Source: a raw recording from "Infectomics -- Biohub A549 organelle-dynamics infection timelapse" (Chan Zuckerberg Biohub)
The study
Live human A549 lung adenocarcinoma cells carrying fluorescent reporters are filmed on Mantis, a combined label-free and light-sheet microscope, to follow organelles over time with and without virus. With this marker the archive holds 9 uninfected fields (well A2) and 45 fields given Dengue virus at MOI 5 (five other wells).

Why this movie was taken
It is one uninfected control field from well A2, with no virus or vehicle added, for comparison with the infected wells. Left: fluorescence, green = TOMM20 (mitochondria), magenta = pAL40 (viral infection reporter). The record does not describe pAL40's design; in general, flavivirus sensors of this kind are anchored in the endoplasmic reticulum and move into the nucleus once the viral protease cuts them. Right: label-free phase of the same field, one plane. 67 frames, 30 min apart, from 4 to 37 h after the other wells were infected (taking the archive's hours post perturbation as the first frame); 0.227 µm per pixel. Fluorescence is a projection that may not span the cells' depth, shown at fixed contrast with gamma 0.7; bright parts can saturate. Bleaching, drift and focus are uncorrected. Other fields of this well may show the same cells. The recording was not chosen for any event.

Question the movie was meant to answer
Without virus, how do the mitochondria, the reporter's location and brightness, and the cells themselves behave over about 33 h?

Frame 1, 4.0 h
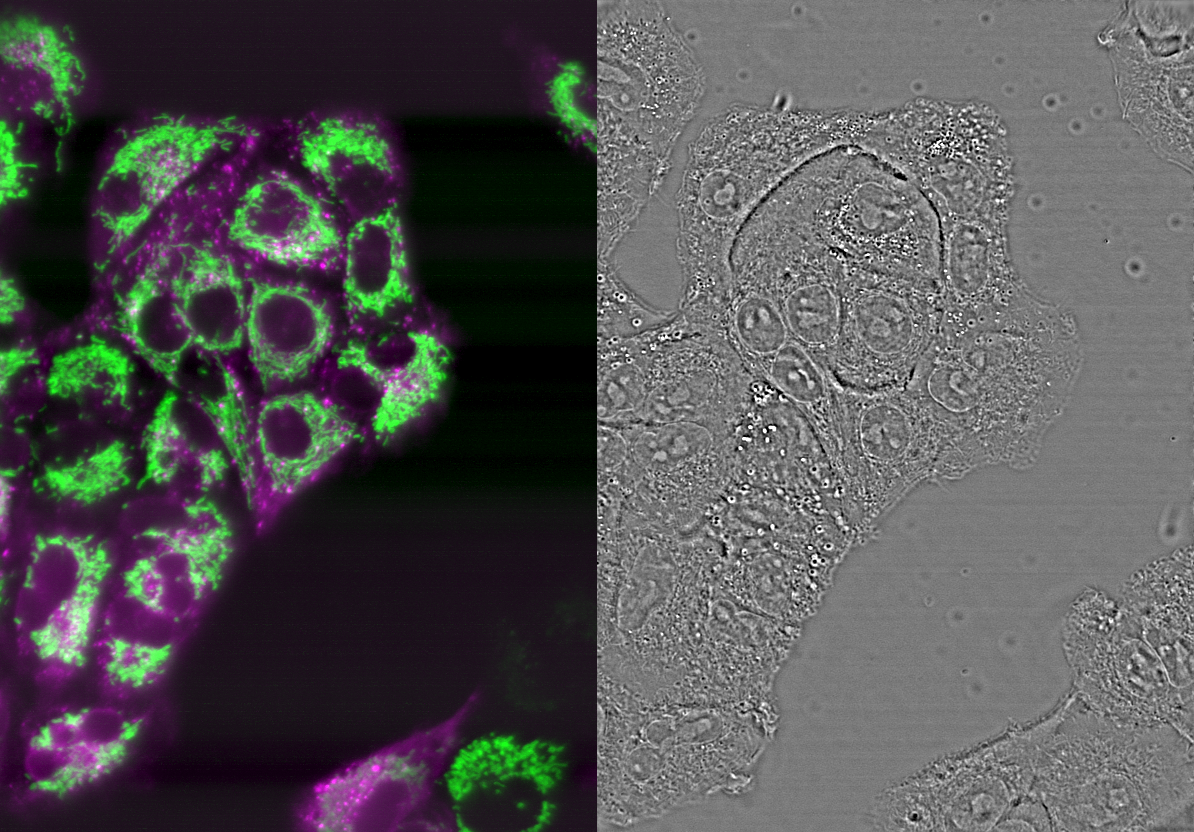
These A549 cells form a spread epithelial island with free edges, still interphase and well attached: nuclei are intact with clear nucleoli, thin ruffled margins reach onto open substrate, and no cell is rounded for division or visibly dying. TOMM20, a receptor of the outer-membrane complex that imports proteins into mitochondria, marks networks that fission, fusion and microtubule transport continually remodel. Here the mitochondria are mostly threads and short rods packed around the nuclei, caging some completely and massing on one side of others, while the thin periphery holds few. In a narrow, wedged cell they align with its long axis, probably along microtubules.

The pAL40 reporter lies in the cytoplasm with bright puncta, and most nuclei are darker, as expected if a flavivirus-type sensor is uncut. The puncta could be secretory or lysosomal compartments, or reporter aggregates. Its level differs between cells, so brightness alone would be a poor sign of infection; nuclear enrichment would say more.

In phase, a sharp curved border encloses several central cells, perhaps a raised or overlapping contact, and some neighbours hold refractile granules, possibly lipid droplets or lamellar bodies. The following hours will show how much growth, crowding and time alone alter these features without virus.

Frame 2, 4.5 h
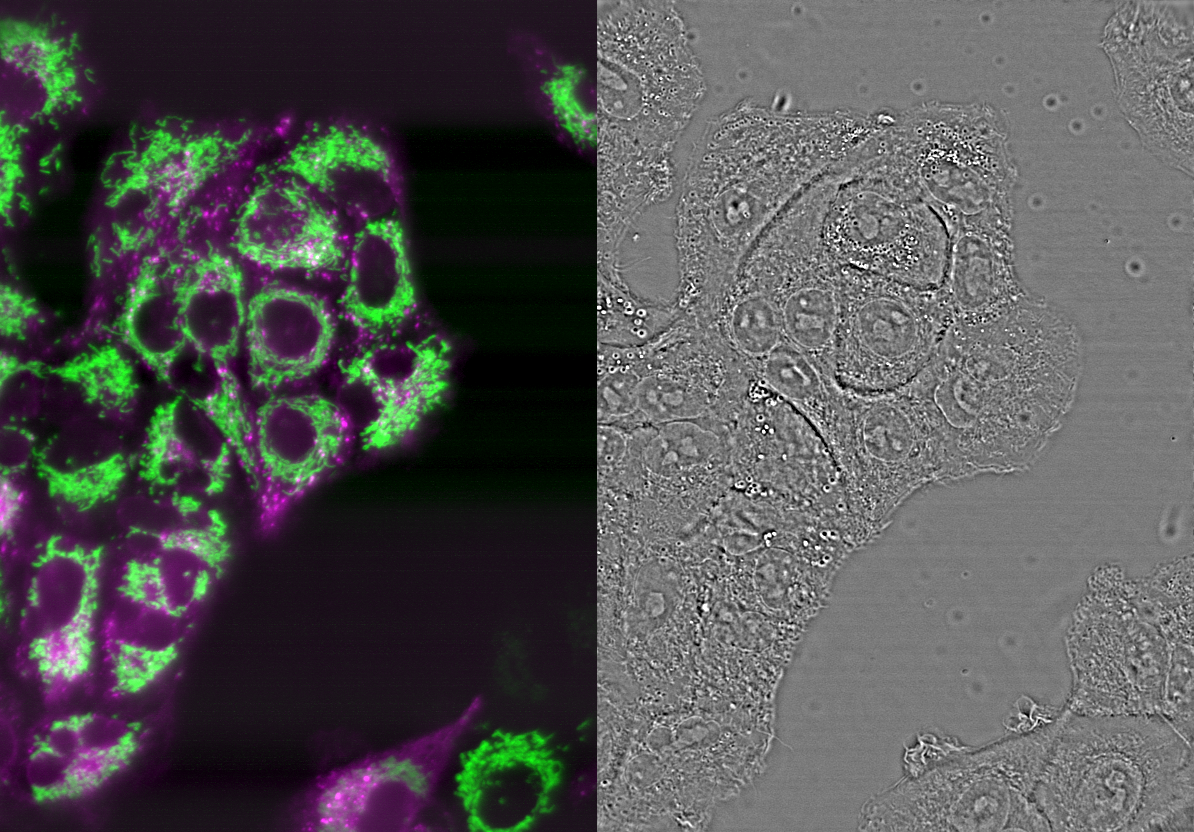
The island is remodelling its contacts while its cells stay in interphase. The sharp curved border has broken up: part of the long arc has faded, segments now outline two of the central cells separately, and a new arc borders the granule-rich cell below. That speed favours the earlier guess of raised or overlapping edges sliding over one another, probably driven by actin, though a single phase plane could also lose an edge through a small height change. Folded ruffles have appeared along the free edge of the neighbouring island, while the main island's outline has moved little.

Mitochondria keep their perinuclear bias but have been redistributed. In the upper-left cell they have spread into looser threads, and in the lowest central cell they have drawn into a rounder cage around the nucleus, probably by transport along microtubules as cell shape changes. Individual fission or fusion events cannot be followed at 30 min intervals.

pAL40 puncta have shifted, but nuclei remain dark, consistent with uncut reporter.

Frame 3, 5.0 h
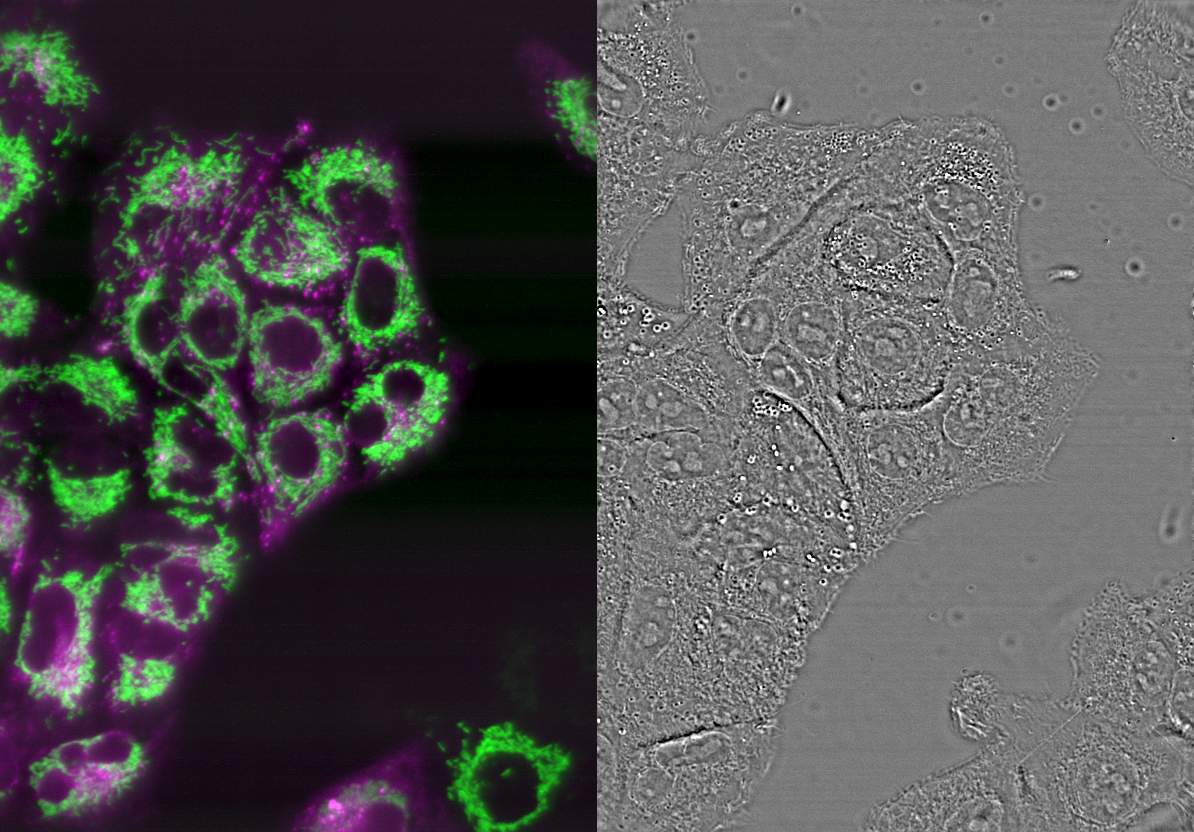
The epithelial sheet is spreading at its edges while its internal contacts keep rearranging. The right-hand lobe has pushed onto open substrate and become angular, suggesting actin-driven protrusion with uneven adhesion or tension along its margin. The upper-left cell and its neighbour now appear to meet across the upper part of the gap between them. The contact arc beside the granule-rich cell has lengthened toward the free edge, and a new one has appeared near the bottom of the island, supporting continued sliding or folding at cell borders.

Mitochondria are following these shape changes: in the upper-left cell, thin threads lie nearly parallel in the looser region, and in the lowest central cell the cage now trails toward its pointed end, consistent with microtubule-guided transport. They show no general fragmentation.

In the neighbouring island, the pAL40-bright cell has withdrawn its tapered process and the separate ruffles have given way to one larger folded protrusion. Nuclei remain reporter-poor, so this motility involves no sign of sensor cleavage.

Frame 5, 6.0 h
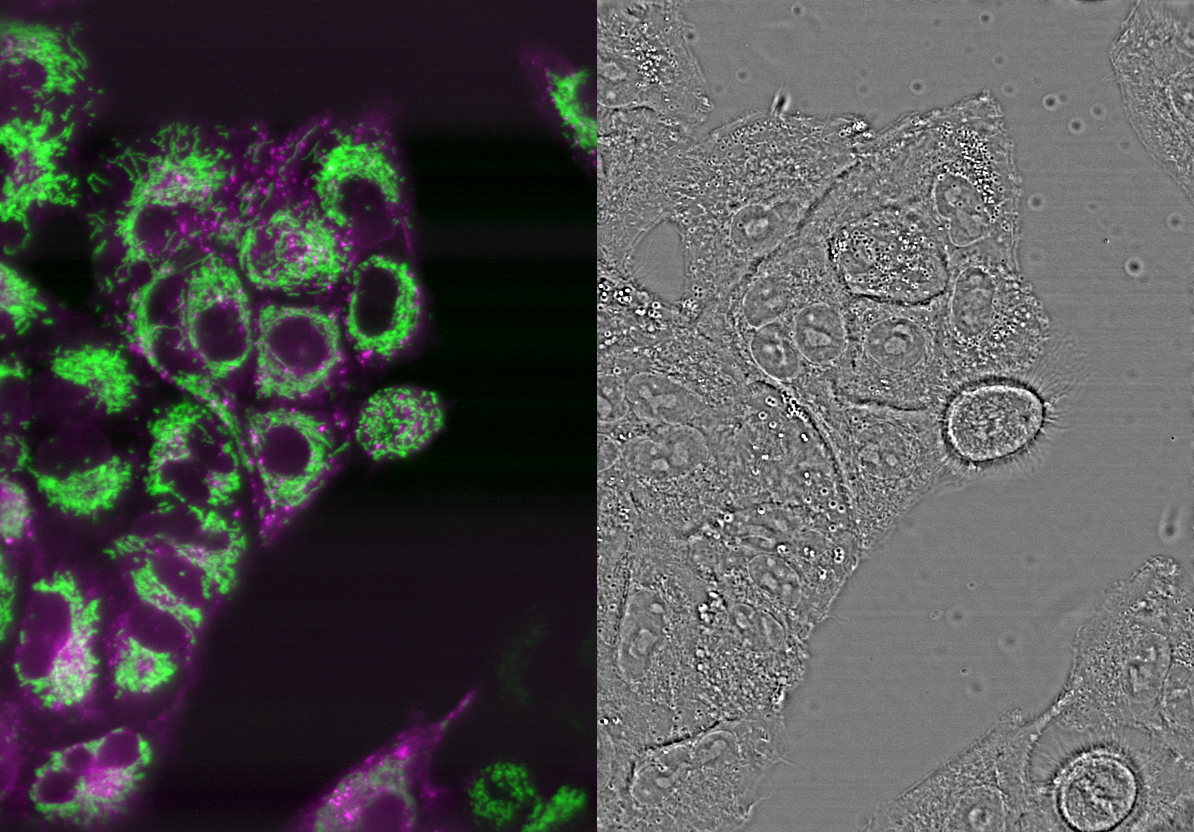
Two cells have entered mitosis: the right-lobe cell and one in the neighbouring island were still spread at 5.5 h, then rounded within 30 min. Both now have bright phase rims fringed with fine retraction fibres, which keep a rounding cell tethered to its former footprint. The smooth outlines and absence of blebs argue against apoptosis. In other cells, Cdk1-driven adhesion loss, cortical actomyosin tension and osmotic pressure cause this rounding.

Their mitochondria have turned from perinuclear networks into short rods scattered through the cell, consistent with mitotic Drp1-mediated fission, which helps share mitochondria between daughters. The nuclear void in TOMM20 is gone from the right-lobe cell, suggesting envelope breakdown, although without a DNA label the stage is uncertain. Its pAL40 puncta are mixed among the mitochondria; nuclear exclusion cannot be used to judge sensor cleavage here.

Interphase neighbours keep their threaded mitochondria and reporter-poor nuclei, and the pAL40-bright cell has re-extended its tapered process, so the earlier withdrawal was temporary.

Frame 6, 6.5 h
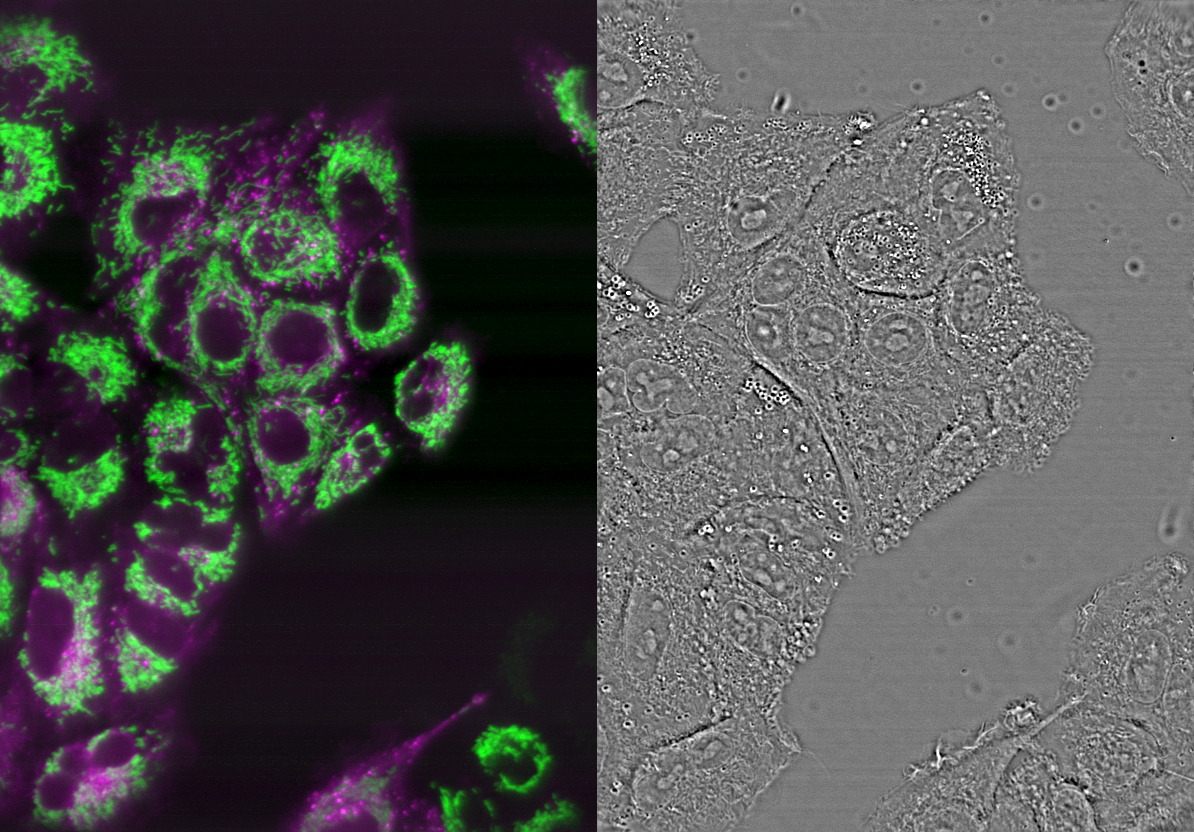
The right-lobe cell has divided, and both daughters have already spread again. Where one rounded cell stood at 6.0 h, two smaller cells now lie flat, one along the island's edge and the other pushing a ruffled margin onto open substrate. Anaphase and cytokinesis therefore fell between frames, and mitosis from rounding to respreading took under an hour, so the 6.0 h cell was probably near metaphase. The retraction fibres probably guided the rapid integrin-based reattachment.

Both daughters received mitochondria, which have gathered from scattered rods into denser rims and short networks around clear spaces, probably the reforming nuclei. pAL40 puncta lie among and inside these rims in both, so the reporter was also shared; the spaces remain mostly dim, with no clear nuclear enrichment.

The mitotic cell in the neighbouring island has flattened too, its mitochondria now ringing a central void. It has probably divided, but its sister is hard to identify. Nearby, the pAL40-bright cell's process has grown longer and thinner, while interphase mitochondria remain threaded.

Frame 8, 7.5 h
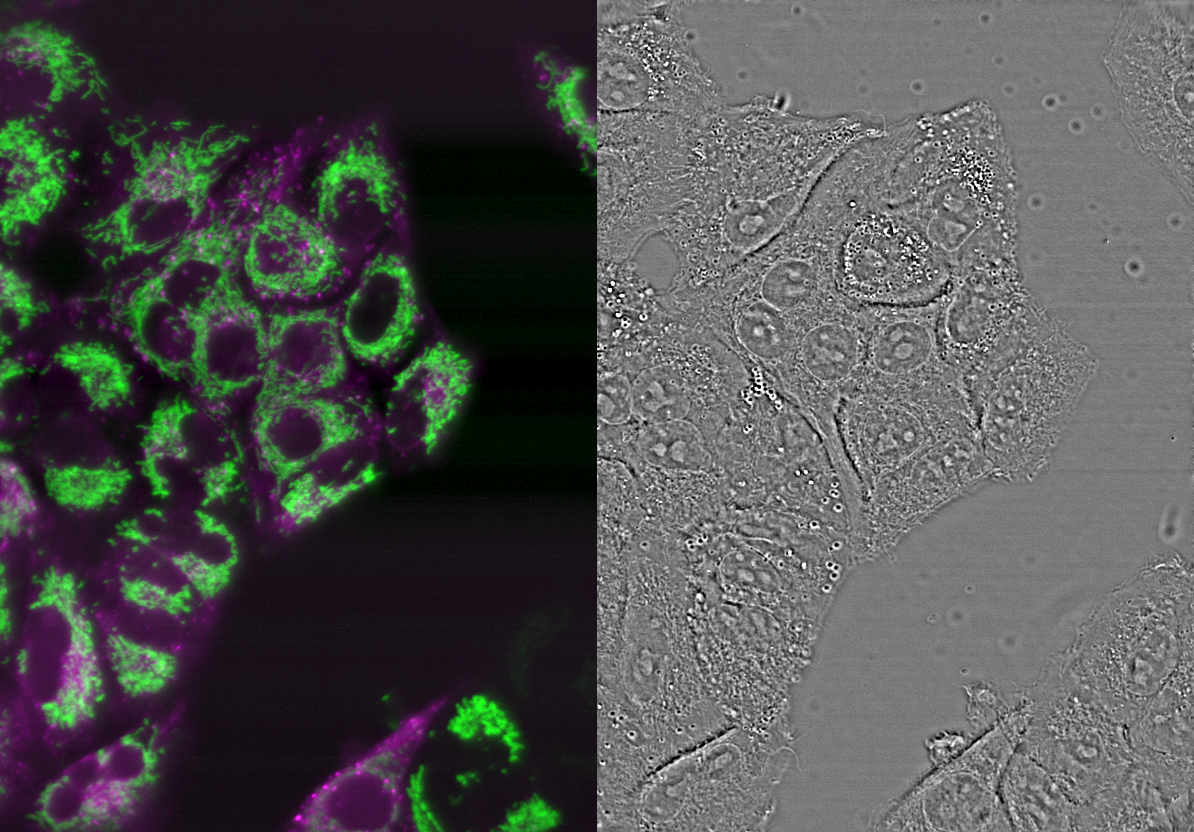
The new daughter cells are re-establishing interphase organisation and becoming polarised. Both right-lobe daughters now show flat nuclei with nucleoli in phase. The mitochondrial rims of 6.5 h have become lopsided by 7.0 h and remain so: in each daughter most mitochondria are massed toward the free edge, with the nucleus toward the sheet. This probably reflects microtubules rebuilding around a centrosome on the open side, as in other migrating epithelial cells, although nuclear displacement would look similar. pAL40 puncta lie mainly within the mitochondrial mass and the nuclei stay dim, so division has left no lasting nuclear reporter.

In the neighbouring island, the post-mitotic cell's ring has opened into a one-sided clump. An adjacent nucleus with mitochondria on its opposite flank may mark the missing sister. The pAL40-bright cell has drawn its thin process into a broad wedge, another reversal of its protrusive cycle.

The sheet is also closing its internal gap, while sharp contacts form along the upper-left cell and around the lowest central cell, perhaps as neighbours press together or overlap.

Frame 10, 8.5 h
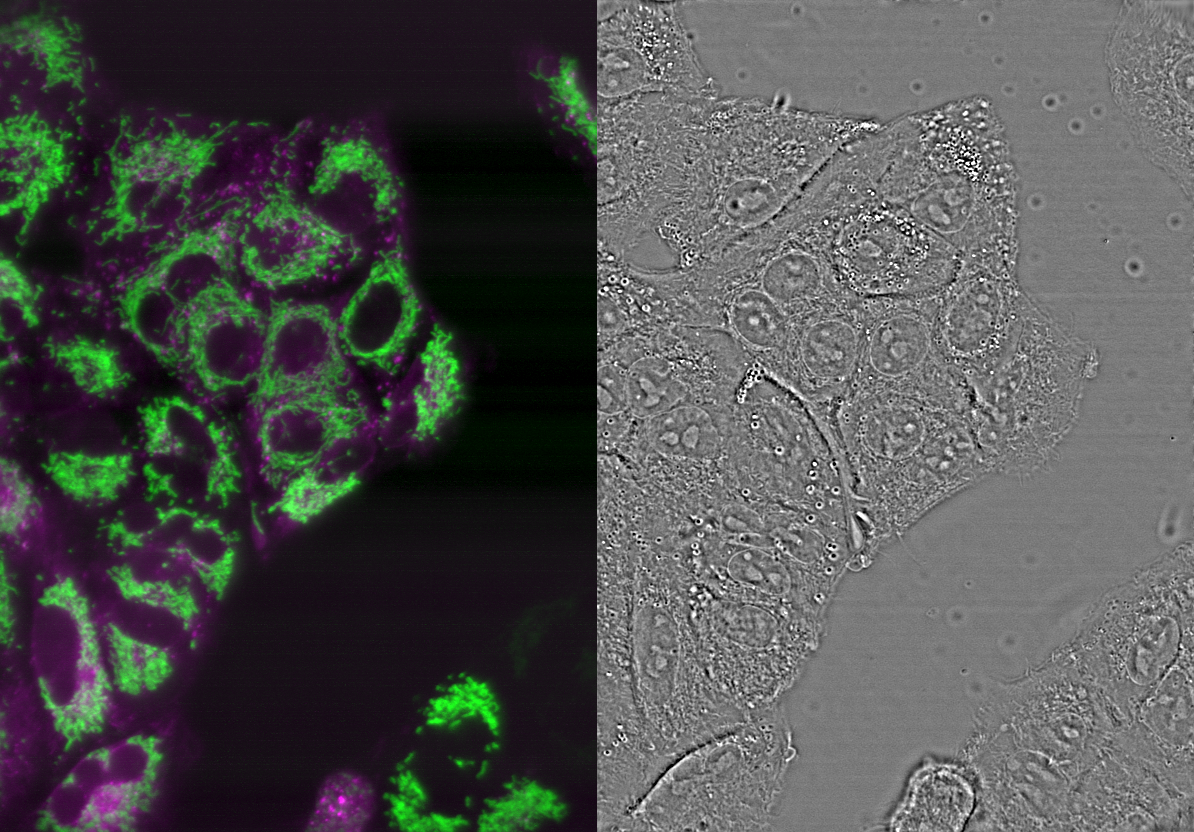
The pAL40-bright cell in the neighbouring island has stopped its cycle of protrusion and withdrawal and is probably entering mitosis. Its folded ruffle and broad wedge had shrunk by 8.0 h, while it was still flat; by 8.5 h it is compact, with a thick bright phase rim. Its dark nuclear space is no longer evident, and reporter with bright puncta fills the rounded body. Envelope breakdown would mix these compartments, so this is not evidence of sensor cleavage. The frame cuts the cell off, and death-related rounding is not excluded; respreading as two cells would settle it.

The right-lobe daughter has smoothed and broadened its lower margin while its mitochondria remain on the open side, supporting lasting polarity. In the granule-rich and lowest central cells, compact mitochondrial cages have loosened into spreading threads, without general fragmentation. Below them, a contact has sharpened into a long arc around an elongated neighbour, probably through renewed overlap or tension. The internal gap persists, so its earlier narrowing has not led to closure.

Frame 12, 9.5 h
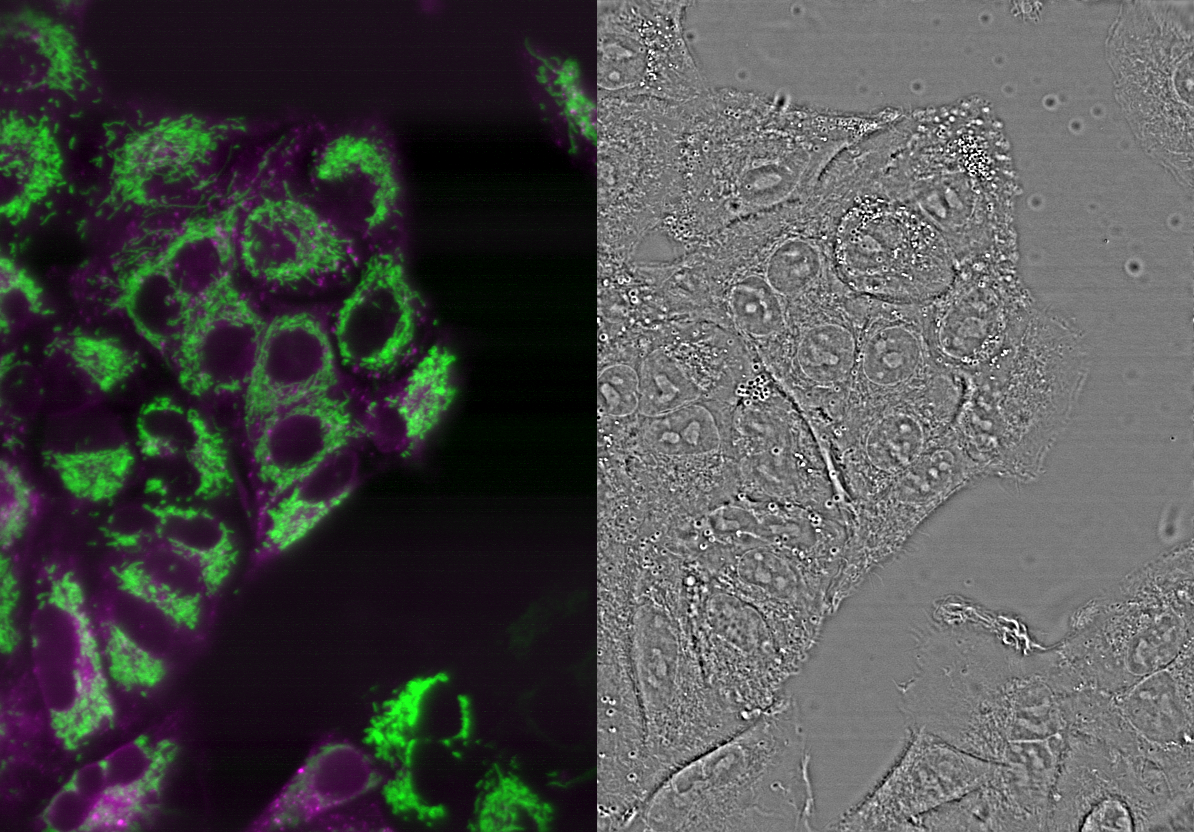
The pAL40-bright cell has come through its rounding alive. By 9.0 h it was flattening around a reporter-poor nucleus, and by 9.5 h it is spread, with a tapered process again. This argues against death and fits mitotic exit, but no sister is identifiable and one may lie outside the frame, so division remains unproven. Either way, its nucleus re-formed or re-emerged without reporter enrichment, so the earlier mixing was transient.

Beside it, the post-mitotic cell's mitochondria have swung from patches around a void toward the open side, where a broad lamella with a folded ruffle now extends. Two adjacent nuclei each lie beside this mitochondrial mass, which supports the earlier missing-sister guess, although one binucleate cell is possible.

In the main island, the right-lobe daughter has flattened its margin into a wider lamella. The granule-rich cell has drawn its mitochondria back into a ring inside a sharper border, so their loosening was reversible. The arcs beside the upper-left and elongated cells have broken or straightened, consistent with shifting overlap and tension at contacts.

